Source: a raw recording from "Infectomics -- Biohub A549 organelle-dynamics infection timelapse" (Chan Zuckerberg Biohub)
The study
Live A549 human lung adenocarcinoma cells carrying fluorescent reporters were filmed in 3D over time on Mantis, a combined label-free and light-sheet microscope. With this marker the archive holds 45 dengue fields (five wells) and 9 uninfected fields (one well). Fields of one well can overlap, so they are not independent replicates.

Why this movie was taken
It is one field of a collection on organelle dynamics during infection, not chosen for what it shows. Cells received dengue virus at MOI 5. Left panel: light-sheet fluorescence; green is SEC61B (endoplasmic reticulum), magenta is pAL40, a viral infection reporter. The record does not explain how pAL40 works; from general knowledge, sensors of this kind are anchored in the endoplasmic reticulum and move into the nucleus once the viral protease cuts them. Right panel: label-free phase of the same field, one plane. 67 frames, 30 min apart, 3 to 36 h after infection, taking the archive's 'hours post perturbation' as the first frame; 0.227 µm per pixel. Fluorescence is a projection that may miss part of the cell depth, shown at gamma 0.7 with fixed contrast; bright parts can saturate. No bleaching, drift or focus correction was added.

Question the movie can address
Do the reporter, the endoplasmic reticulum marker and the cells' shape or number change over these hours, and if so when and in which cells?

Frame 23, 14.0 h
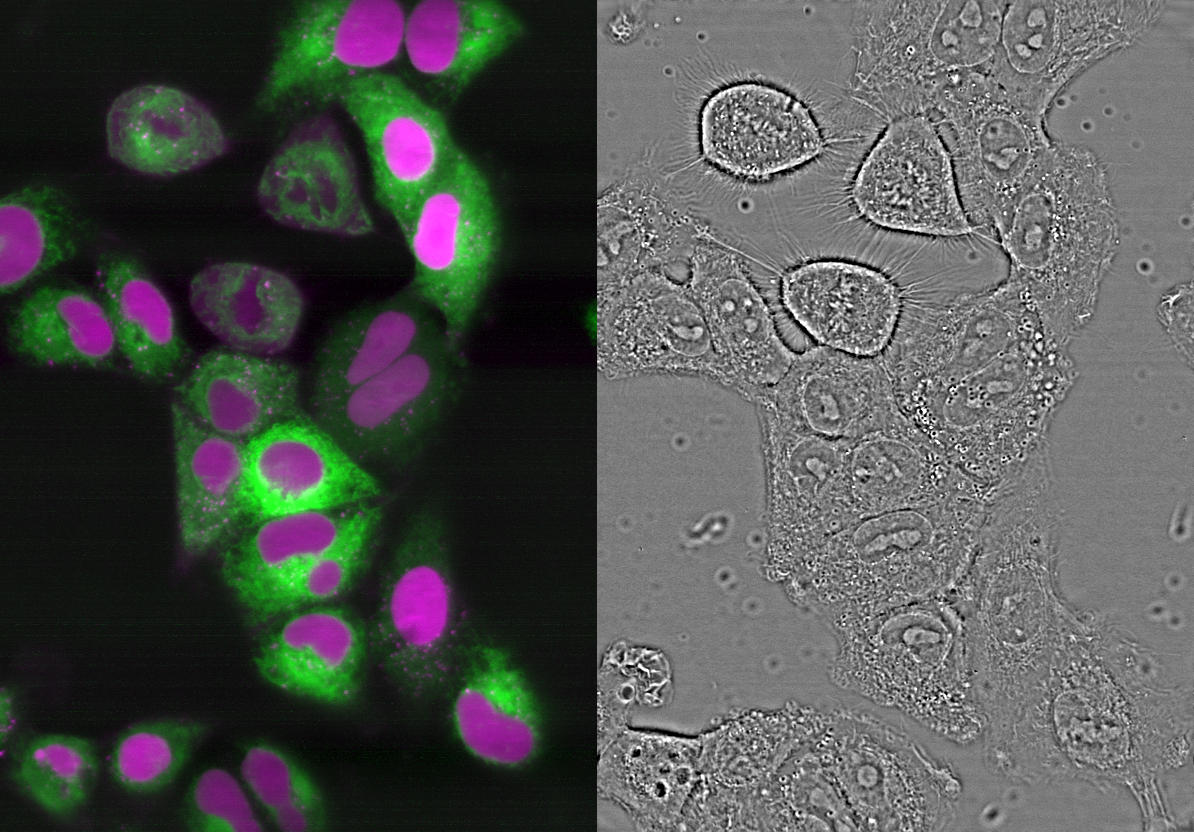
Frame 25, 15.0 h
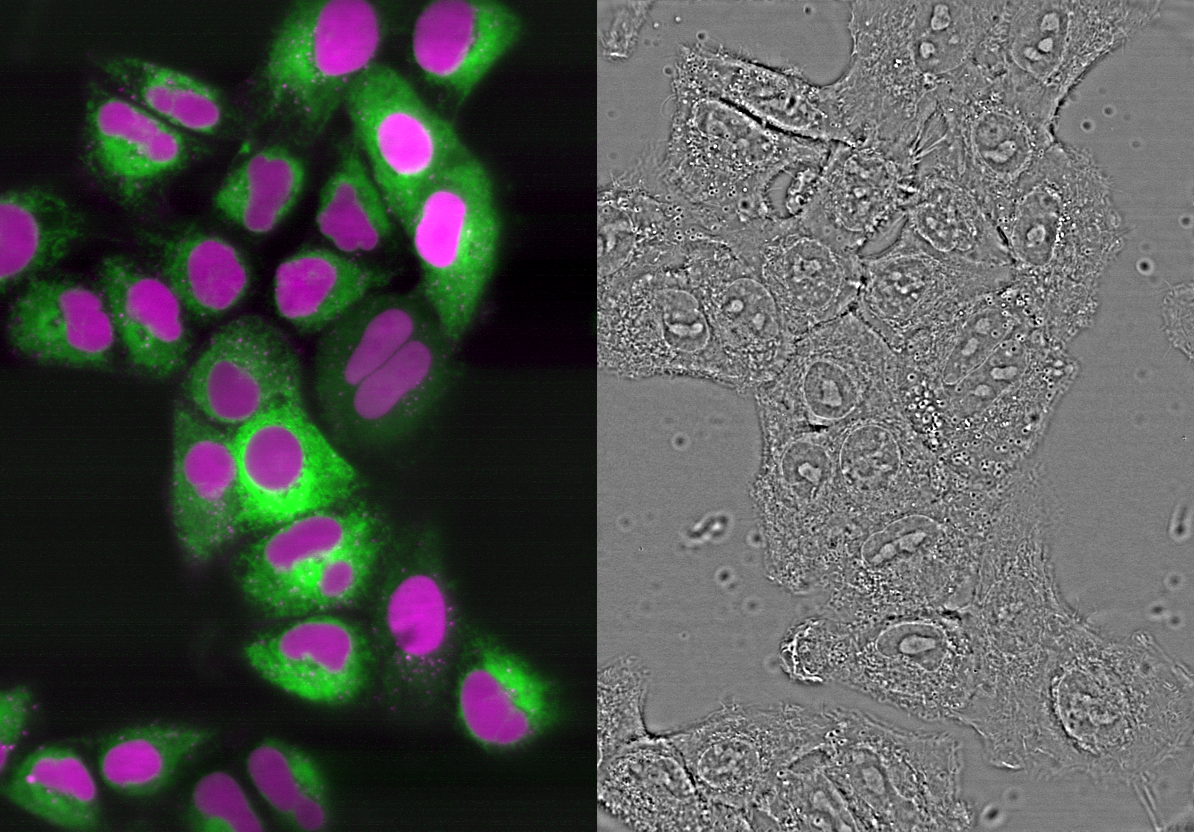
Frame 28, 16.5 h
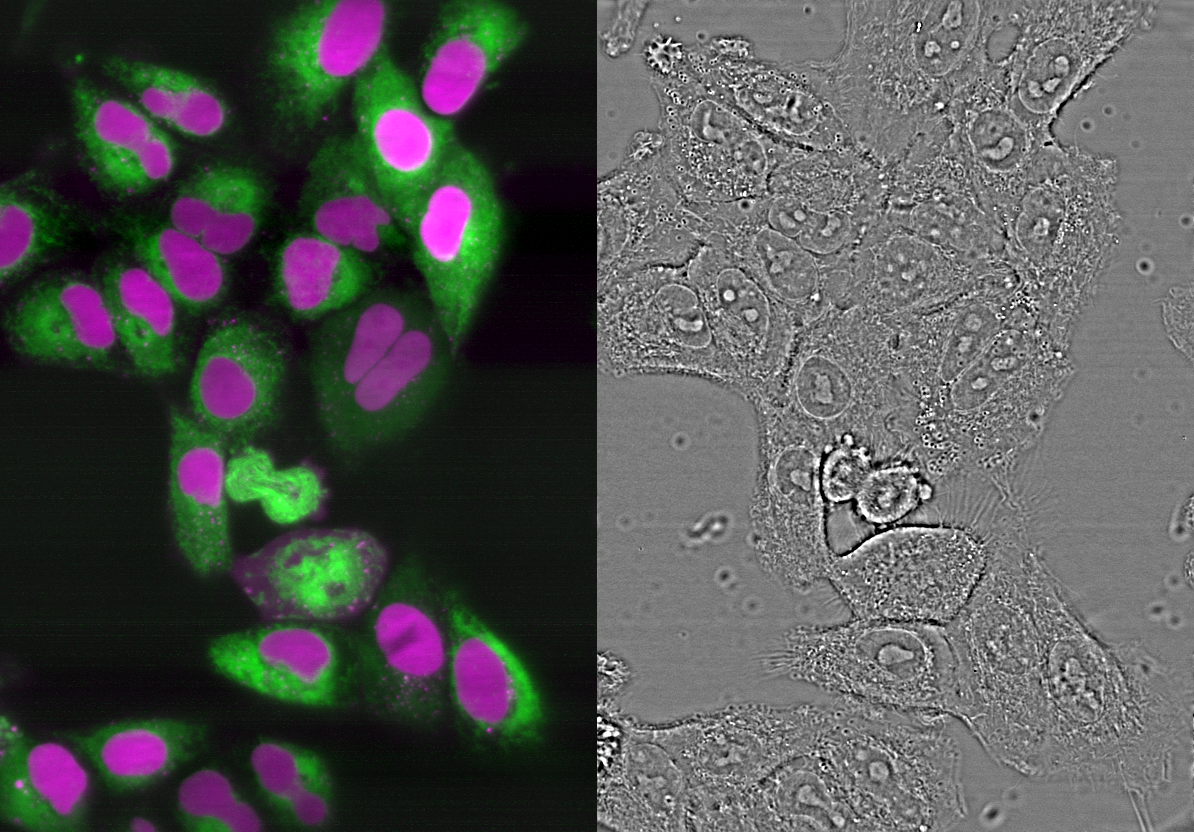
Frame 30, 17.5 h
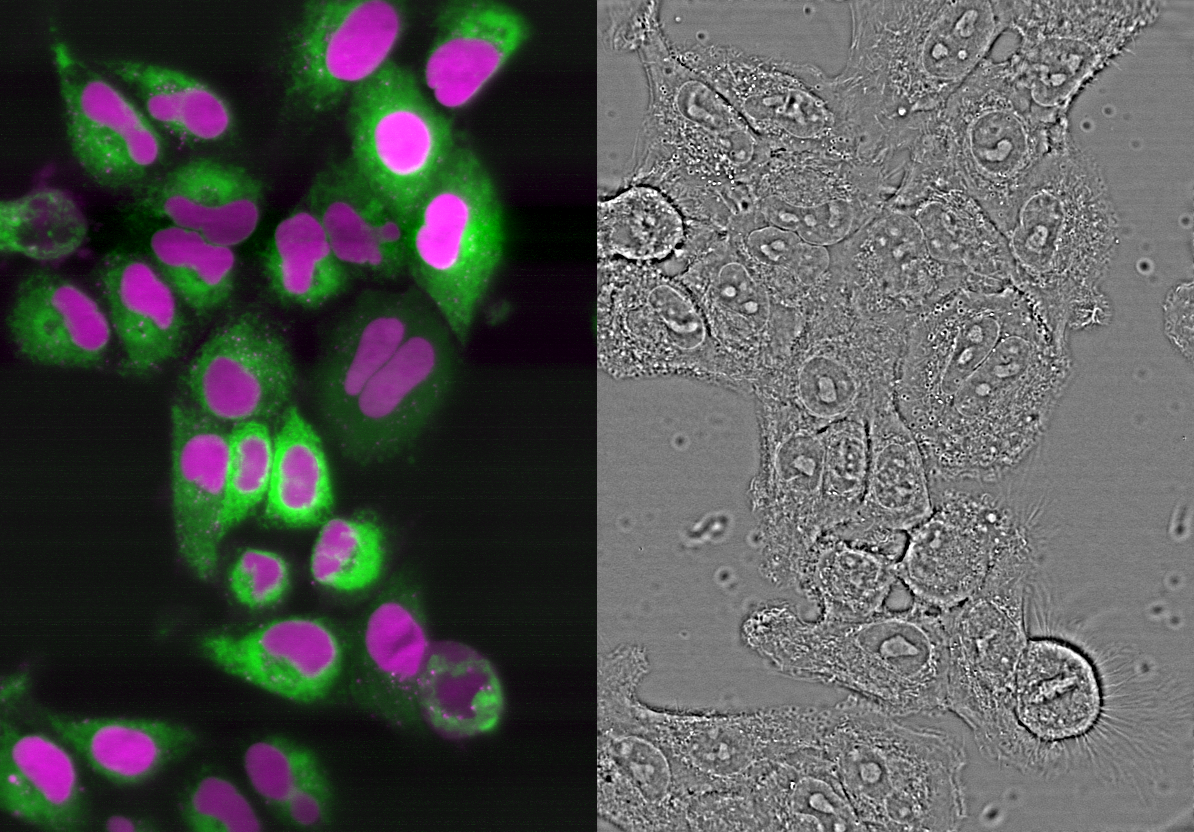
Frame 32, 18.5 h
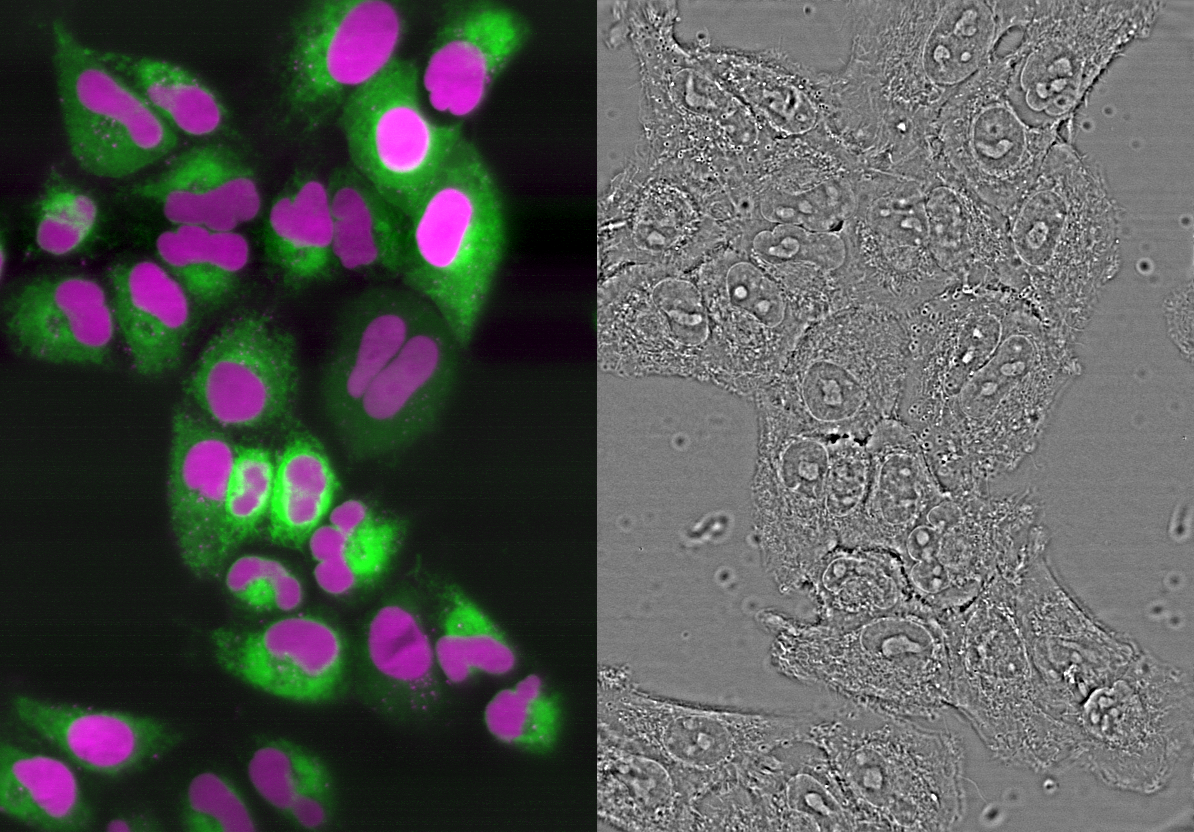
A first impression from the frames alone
Reporter-positive cells finish one mitosis, but I see none of their daughters complete a second. Seen: daughters born at about 4-5 h, before nuclear pAL40 rose, later divide: upper-right pair at about 23 and 30 h, one upper-edge daughter at about 23 h. None of the daughters I can follow from reporter-positive mothers at 14-18 h is seen to complete a division by 36 h. The one that rounds with dispersed reporter (lower right, 34 h) yields no daughters. Inference: infection may spare the mitosis already under way and block or damage the next cycle, which would refine the note that infected cells keep dividing. Caveat: follow-up is 18-22 h, little longer than the fastest interdivision time here, and some cells die or leave.

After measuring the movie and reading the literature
Do dengue-infected lung cells divide twice?
None of 15 late-born daughters of dengue-infected lung cells was seen to divide again in this film, but uninfected cells here take about 26 hours between divisions and the film ends 9 to 22 hours after these births, so it cannot show a block; four infected fields together only hint that infection slows the next division.

Tests against a block come first. In the main movie, 0 of 15 late-born daughters divided again, but that does not differ from uninfected cells (p=0.25) or from the same movie's early daughters (p=0.16). Over four dengue fields, 0 of 25 daughters of bright-reporter mothers divided again, where about 4.3 were expected (p=0.11 against uninfected). They do not differ from daughters of dim or negative mothers, of which 7 of 36 divided (p=0.22). A cycle-phase marker, a viral stain and more control wells would be needed and are not available.

What is seen: eight main-movie cells with bright reporter nuclei complete mitosis at 13.5-18 h, so nuclear reporter does not prevent a first mitosis. Five of their 15 daughters end dead or dying and none divides. The cell rounding at 34 h collapses without visible plate or furrow. The contrast with early daughters is modest: 3 of 10 divided again, while 6 stayed undivided for 25-33 h.

The control explains most of this. In two uninfected fields 17 of 36 daughters divided again, 18-30 h after birth, median 26 h; only 30% had done so by 21.75 h. The late main daughters were followed for 9-22 h, so about two divisions were expected. The film's end, not the projection, can make this null.

Pooling gives a hint of something wider. Only 7 of 61 dengue daughters divided again, against 17 of 36 uninfected (p=0.001 permuting sister pairs; p=0.0185 with follow-up capped at 26.5 h). By 24 h it was 5 of 24 against 10 of 21. But this treats pairs as independent of field, and the fields vary: controls 5 of 15 and 5 of 6, dengue 2 of 9, 0 of 4, 0 of 3 and 3 of 8. The A4 dengue field overlaps the slower control. There is one control well, and tracking was by eye and unblinded. Nor is any arrest absolute: an A4 daughter of a dim mother, reporter-positive almost from birth, divided at 22.5 h.

I therefore think slower cycling after infection is plausible (about 55%), a block set by the mother's reporter state unlikely (about 15%), and cause and mechanism untested.

The nearest paper opened, PMC3966871, found mitotic kinases and cyclin B1 reduced in dengue-infected A549 and proposed a G2/M or M-phase blockage. Zika disturbs mitosis in neural progenitors (PMC5180086). The record says nothing on division. What remains new is only live interdivision timing, here inconclusive. The remaining fields and a longer film would decide it.

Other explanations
(a) Pure censoring. For: main late daughters, p=0.25; all bright-mother daughters, 4.3 expected, 0 of 25 seen, p=0.11. Against: 6 of 10 early main daughters also stay undivided for 25-33 h. Sufficient for the main movie ~85%.

(b) Reporter state at the mother's mitosis decides (the reader's idea). For: 0 of 25 against 7 of 36. Against: p=0.22 once follow-up is allowed for; most daughters of dim or negative mothers (29 of 36) were not seen to divide either. ~12%.

(c) Field, density or control-well differences. For: control fields differ strongly (2 of 17 vs 5 of 6 by 22 h), one control well. Against: the slower control field alone still exceeds dengue (p=0.006, pairs as units). ~30% as main cause of the pooled gap.

(d) Death or loss before mitosis. For: 5 of 15 main late daughters end dead or dying. Against: 10 of 15 remain alive and undivided. Contributor, ~20%.

(e) Damaged first mitosis, from lobed nuclei. Against: uninfected daughters are lobed too, and a lobed A4 daughter rounded up and later divided. ~8%.

(f) Paracrine interferon response or light dose. Not testable here.

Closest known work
Nearest: PMC3966871 (opened by keyword and one long passage). SILAC proteomics of DENV-2-infected A549 at 24 h: cyclin B1, CDK1/2/4, Aurora A/B, PLK1 and Ki-67 fall; the authors say it 'points to a blockage during the G2/M phase or during progression or exit from M phase'. Same: cell line, virus, time scale, impaired cycling. Differs: bulk protein, no live lineages.

PMC5180086 (opened by keyword): Zika in neural progenitors, ~50% fewer Ki-67+ cells and abnormal mitoses by live imaging. Same: related virus, live mitoses. Differs: cell type; aberrant mitosis, not a missing next one.

PMC9640912 (opened by keyword): dual ER and protease reporter in DENV-infected U2OS. Same kind of sensor; the returned passages contain no division analysis.

Helt & Harris 2005 (not opened; as cited in PMC3966871): DENV-2 did not affect the cycle of Huh-7 or C6/36.

Left as new: only interdivision times in live lineages, and these are inconclusive.

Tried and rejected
- Grouping in my first version: I called 31 daughters 'clearly reporter-positive'. Three of those mothers had nuclear red of 67-92, within the early-mother range of 46-100. They are now in the dim group: bright 25 daughters, dim or negative 36. The earlier p=0.056 became 0.11, which weakens the claim.
- One B4 early-mother reading (179 red with 135 green) likely hit perinuclear signal; its daughters were grouped by appearance.
- Early-vs-late contrast in the main movie as proof: p=0.16.
- 34 h rounding cell as failed mitosis: not shown.
- Lobed nuclei as virus damage: also in uninfected cells.
- Large expected counts from cumulative hazard (35 for the early-born group): not relied on, thin tail.
- Nuclear reading at A4 frame 60 missed the nucleus; images used instead.
- Could not be run: cycle-phase or viral-protein stain, more control wells, fifth dengue well (B3; limit of five movies), blinded tracking, a field-level test (2 against 4 fields is too few).
- Projection: could swap overlapping cells or hide part of a cell, and 30 min sampling could miss a brief plate. A completed division would still leave an extra nucleus, so it is unlikely to hide many. Averaging does not apply. The narrow field loses daughters at the edges, and the 36 h cut-off does produce the null.

